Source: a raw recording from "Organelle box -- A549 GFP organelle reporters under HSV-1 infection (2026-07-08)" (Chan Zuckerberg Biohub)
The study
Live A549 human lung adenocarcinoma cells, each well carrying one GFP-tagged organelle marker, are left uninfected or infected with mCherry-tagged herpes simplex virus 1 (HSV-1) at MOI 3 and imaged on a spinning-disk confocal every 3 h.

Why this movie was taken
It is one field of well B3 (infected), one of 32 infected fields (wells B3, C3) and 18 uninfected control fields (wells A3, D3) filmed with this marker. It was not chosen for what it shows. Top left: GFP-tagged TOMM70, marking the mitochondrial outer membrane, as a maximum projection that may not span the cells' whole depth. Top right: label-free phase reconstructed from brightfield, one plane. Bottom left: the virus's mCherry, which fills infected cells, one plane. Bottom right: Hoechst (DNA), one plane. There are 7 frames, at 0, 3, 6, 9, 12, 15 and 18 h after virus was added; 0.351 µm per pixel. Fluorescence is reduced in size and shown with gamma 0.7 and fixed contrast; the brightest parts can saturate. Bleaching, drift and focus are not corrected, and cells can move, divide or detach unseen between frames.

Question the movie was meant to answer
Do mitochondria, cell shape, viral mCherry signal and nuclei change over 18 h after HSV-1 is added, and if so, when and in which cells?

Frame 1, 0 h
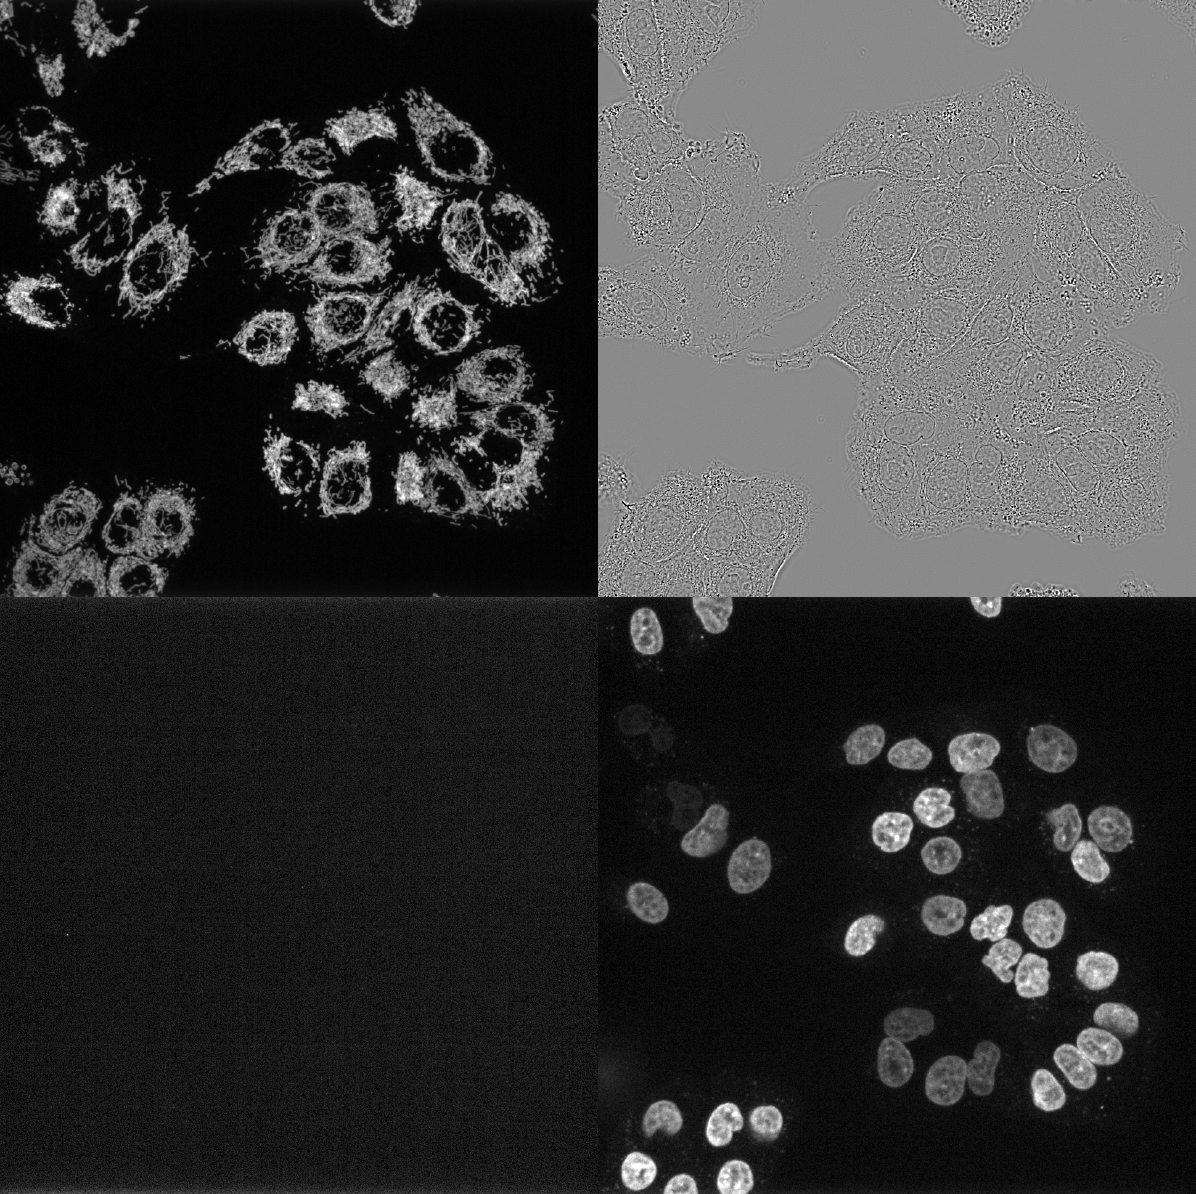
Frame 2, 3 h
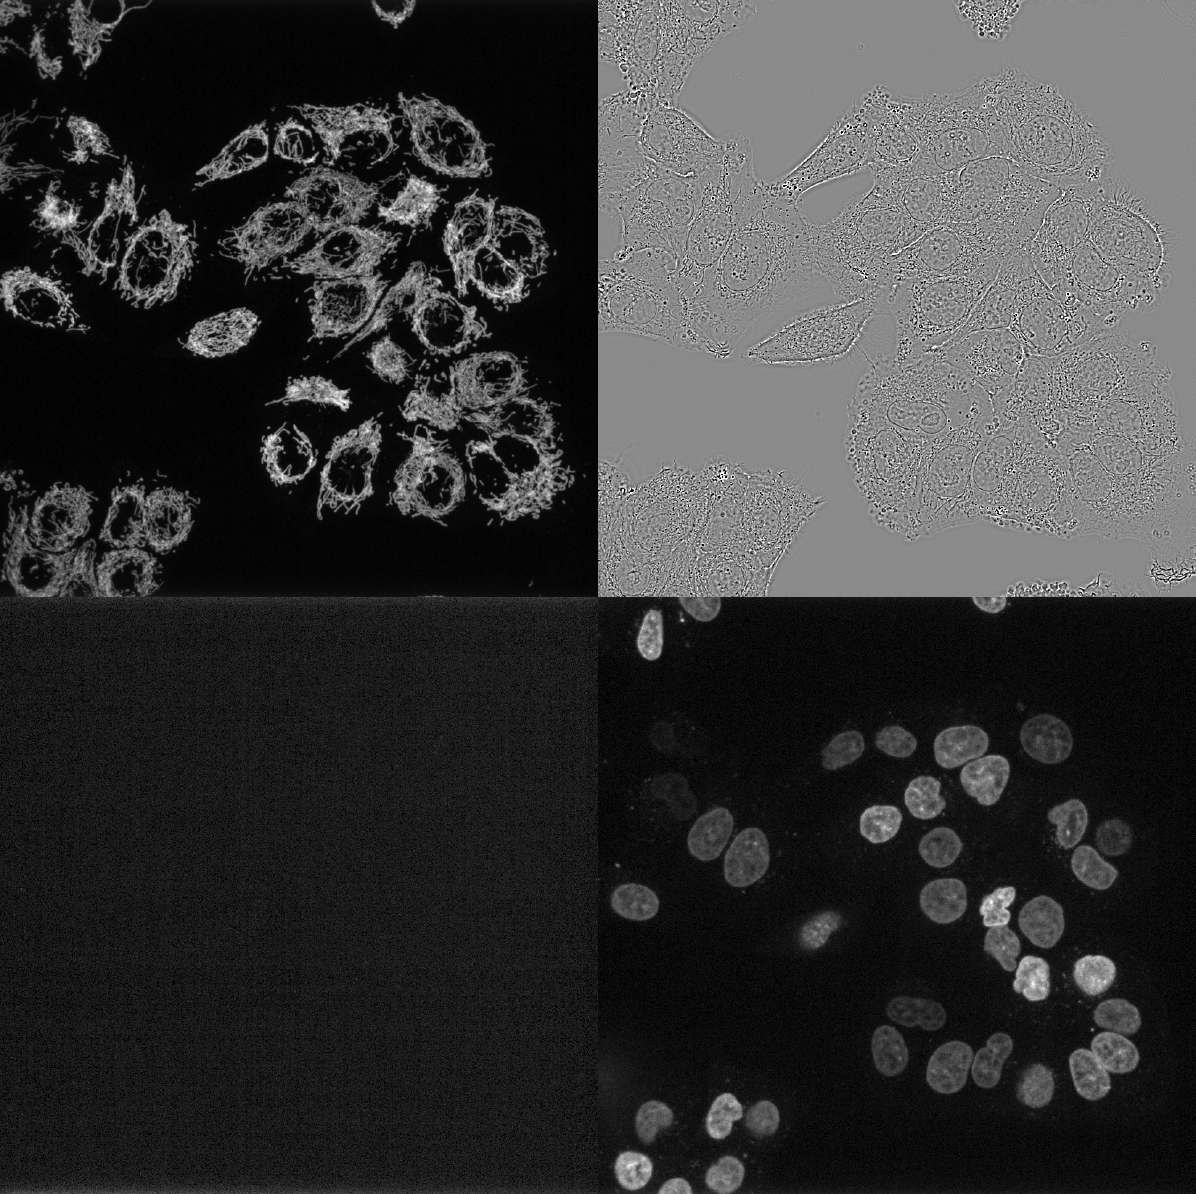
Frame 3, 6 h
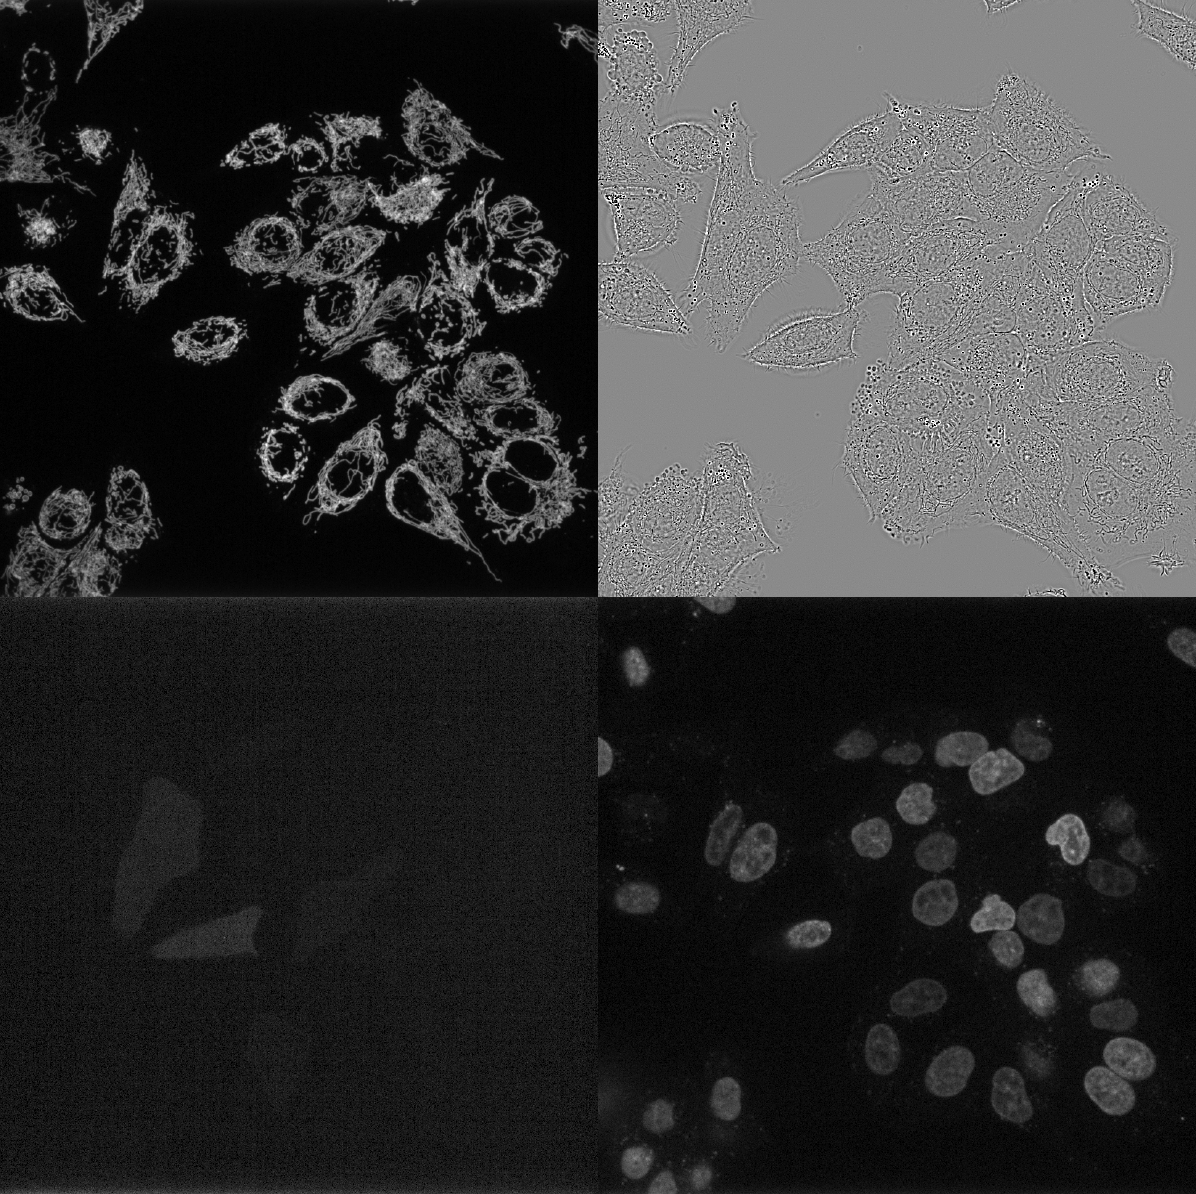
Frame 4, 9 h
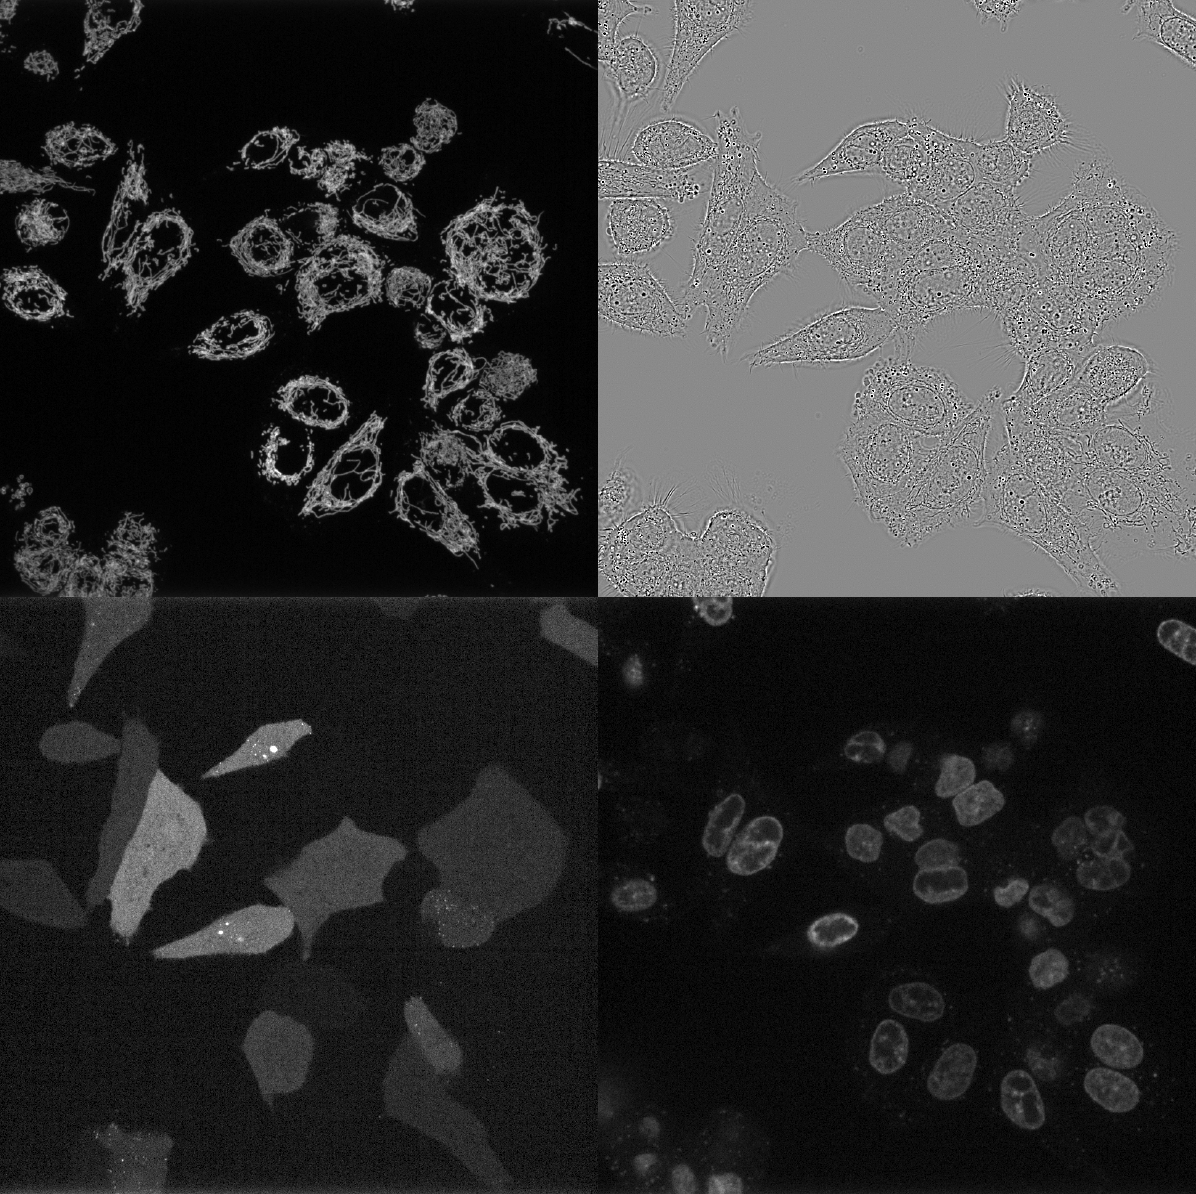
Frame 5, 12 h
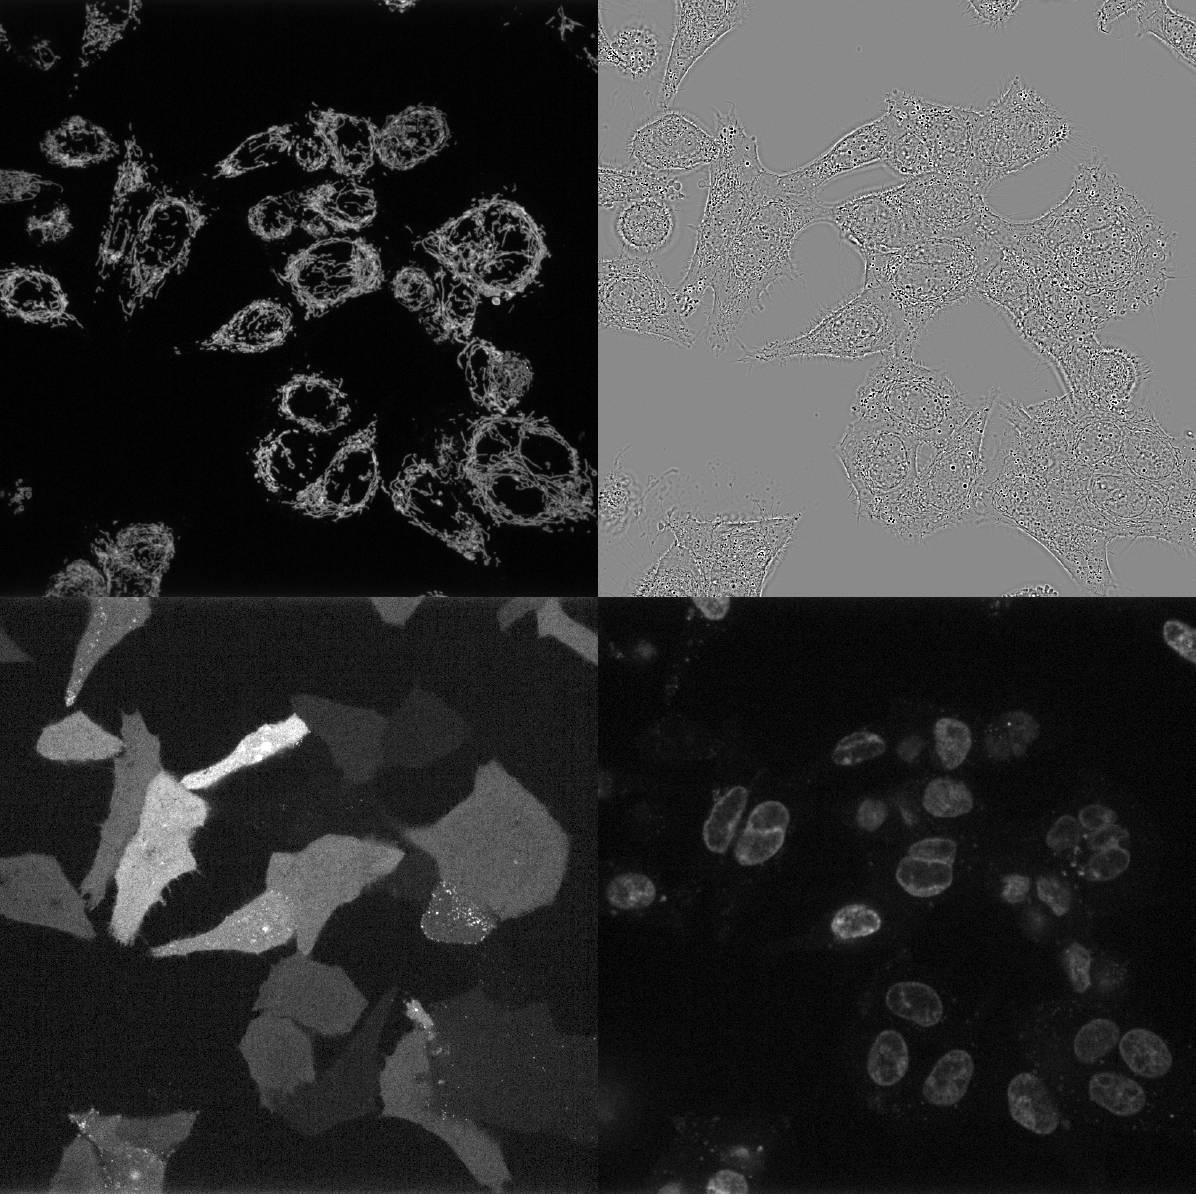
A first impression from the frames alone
Mitochondria lengthen hours before the viral reporter is detectable. Seen: from 3 h many networks have longer tubules and fewer free tips, while mCherry is at background; tubules stay long to 9 h in bright and dark cells alike. The earlier notes report the same shift in two other infected fields and not in three uninfected ones. Known: HSV-1 has been reported to elongate mitochondria. Inference: an entry-stage event, incoming tegument proteins, host shutoff, stress-induced hyperfusion or a factor in the inoculum could act on all cells. Two infected wells leave a well effect possible.

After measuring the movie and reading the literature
Mitochondria lengthen slightly before the herpes reporter appears
In three fields from two wells of lung cells given herpes simplex virus, mitochondria looked longer 3 hours later in 38 of 43 tracked cells, before the virus's red reporter could be seen, against 14 of 28 in three uninfected fields, but the change is modest, its cause is untested, and similar early lengthening is already published.

The reader saw mitochondria lengthen by 3 h, before mCherry. The lengthening is real but modest; its persistence to 9 h and its cause are not established. The set holds no mock or inactivated inoculum, so the causal test cannot be run, and there are only two wells per condition.

Paired scoring is the strongest support. With the sides shuffled, the 3 h image of the same cell looked longer in 38 of 43 infected cells and 14 of 28 uninfected cells (p=0.0007), in all three infected fields. I was not naive to the movies, cells share wells, the first set alone gave p=0.12, and without ties the contrast weakens (34/36 vs 12/15, p=0.14).

Tip counts agree in direction. From 0 to 3 h they fall about 9% in B3_13 and 16% in C3_7; in C3_15 about 4%, within error and threshold dependent. At 3 and 6 h all infected fields lie below all controls, partly because control A3_5 rises. Cell-level evidence is weaker: infected against control p=0.09, and by 6 h paired B3_13 cells are back at baseline. 

The pictures are maximum projections that may miss depth, reduced in size and gamma adjusted, so crossing tubules can read as joined. Equalising sharpness keeps the effect in B3_13 and C3_7; restricting to sparse regions keeps it in those two but also shows a fall in uninfected D3_4 and none in C3_15. Cell flattening or changes in sampled depth cannot be excluded without the stacks.

By 9 h only B3_13 remains clearly below its start. All infected fields end above it at 18 h, but so does A3_5, by more than B3_13, so late fragmentation is not securely viral.

No cell of 65 is mCherry positive at 3 h; 62 of 62 are at 15 h. Dark cells at 3 h are therefore probably infected but not yet reporting (inference). Tip density does not track mCherry at 6 or 9 h, which fits reporter lag and equally an inoculum-wide effect. Tegument, host shutoff and hyperfusion are untested.

The kind of change is known. The nearest paper opened, PMC11045090, reports elongation at 4 hpi in MEFs; PMC9262197 reports it in early-stage U2OS cells. What remains is a small extension: the same A549 cells followed live, in three fields of two wells, lengthening by 3 h ahead of the reporter. Mock and inactivated inocula in many wells would decide whether infection is needed.

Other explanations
1. Inoculum, medium-change or well effect (handling, soluble factors in the stock, two infected against two control wells). For: unrelated to mCherry level; the record does not say whether controls got a mock inoculum. Against: present in both infected wells by scoring. About 0.22, inferred; cannot be tested here.
2. Settling after imaging starts shared by all wells, or projection, focus and density bias. For: controls judged without ties also lean to longer, 12/15; D3_4 tips fall in sparse regions; a 0.6 px blur alone shifts the metric by -0.65. Against: control fields show no overall excess (14/28), and the infected fall survives sharpness matching in B3_13 and C3_7. About 0.13.
3. A distinct entry-stage or bystander signal (tegument proteins, host shutoff, stress-induced hyperfusion) ahead of viral gene expression. For: precedes the reporter, not graded with it. Against: reporter lag explains both. About 0.1.

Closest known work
NEAREST: PMC11045090 (opened by passages): cryo soft X-ray tomography of MEFs shows elongated mitochondria developing at 4 hpi and more at 8 hpi; by SBF-SEM, length 2.0 to 2.8 µm at 8 hpi. Same virus, same direction, nearly the same time. Differs: MEFs, different cells at each time, no comparison with reporter onset; it also reads its mitochondrial counts as early fragmentation followed by fusion. Left as new: the same A549 cells before and 3 h after virus, ahead of a reporter, with reversal by 9-18 h. 
PMC9262197 (opened by passages): timestamp HSV-1 in U2OS; long mitochondria more frequent at early and late stages; the S4 Fig caption (6 and 16 hpi confocal) suggests the same look. Differs: early stage defined by ICP0 expression, no 3 h point found in the passages, still elongated at 16 h. 
PMC8609356 (opened by passages): THP-1 at 18 h show fragmentation, resembling the late phase; cites hyperfusion through UL12.5 in a mouse model. 
PMC13585023 (preprint, opened by passages): HSV-1 lowers long OPA1 and limits fusion; opposite direction. 
PMC9366835 (opened by passages): organelle contacts in HCMV and HSV-1; no early elongation in the passages read. 
PMC13336329 (not opened, search result): review of stress-induced hyperfusion.

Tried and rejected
Branch-segment length and component size: noisy, or dominated by touching cells. Structure-tensor coherence: rises 0 to 3 h clearly in B3_13 and C3_7, slightly in D3_4, not in C3_15; pooled p=0.05. Tubule width falls 3.63-3.64 to 3.50-3.52 px in infected fields, but also 0.02 to 0.07 px in controls, and dimming could contribute. Dark against bright cells: no difference. Dimming 9%: +0.2. Sharpness matching: effect kept in B3_13 and C3_7. Sparse regions: no change in C3_15, and a fall in D3_4. Late fragmentation as infection-specific: not secure, since uninfected A3_5 rises by 2.9, more than infected B3_13 at 1.5.

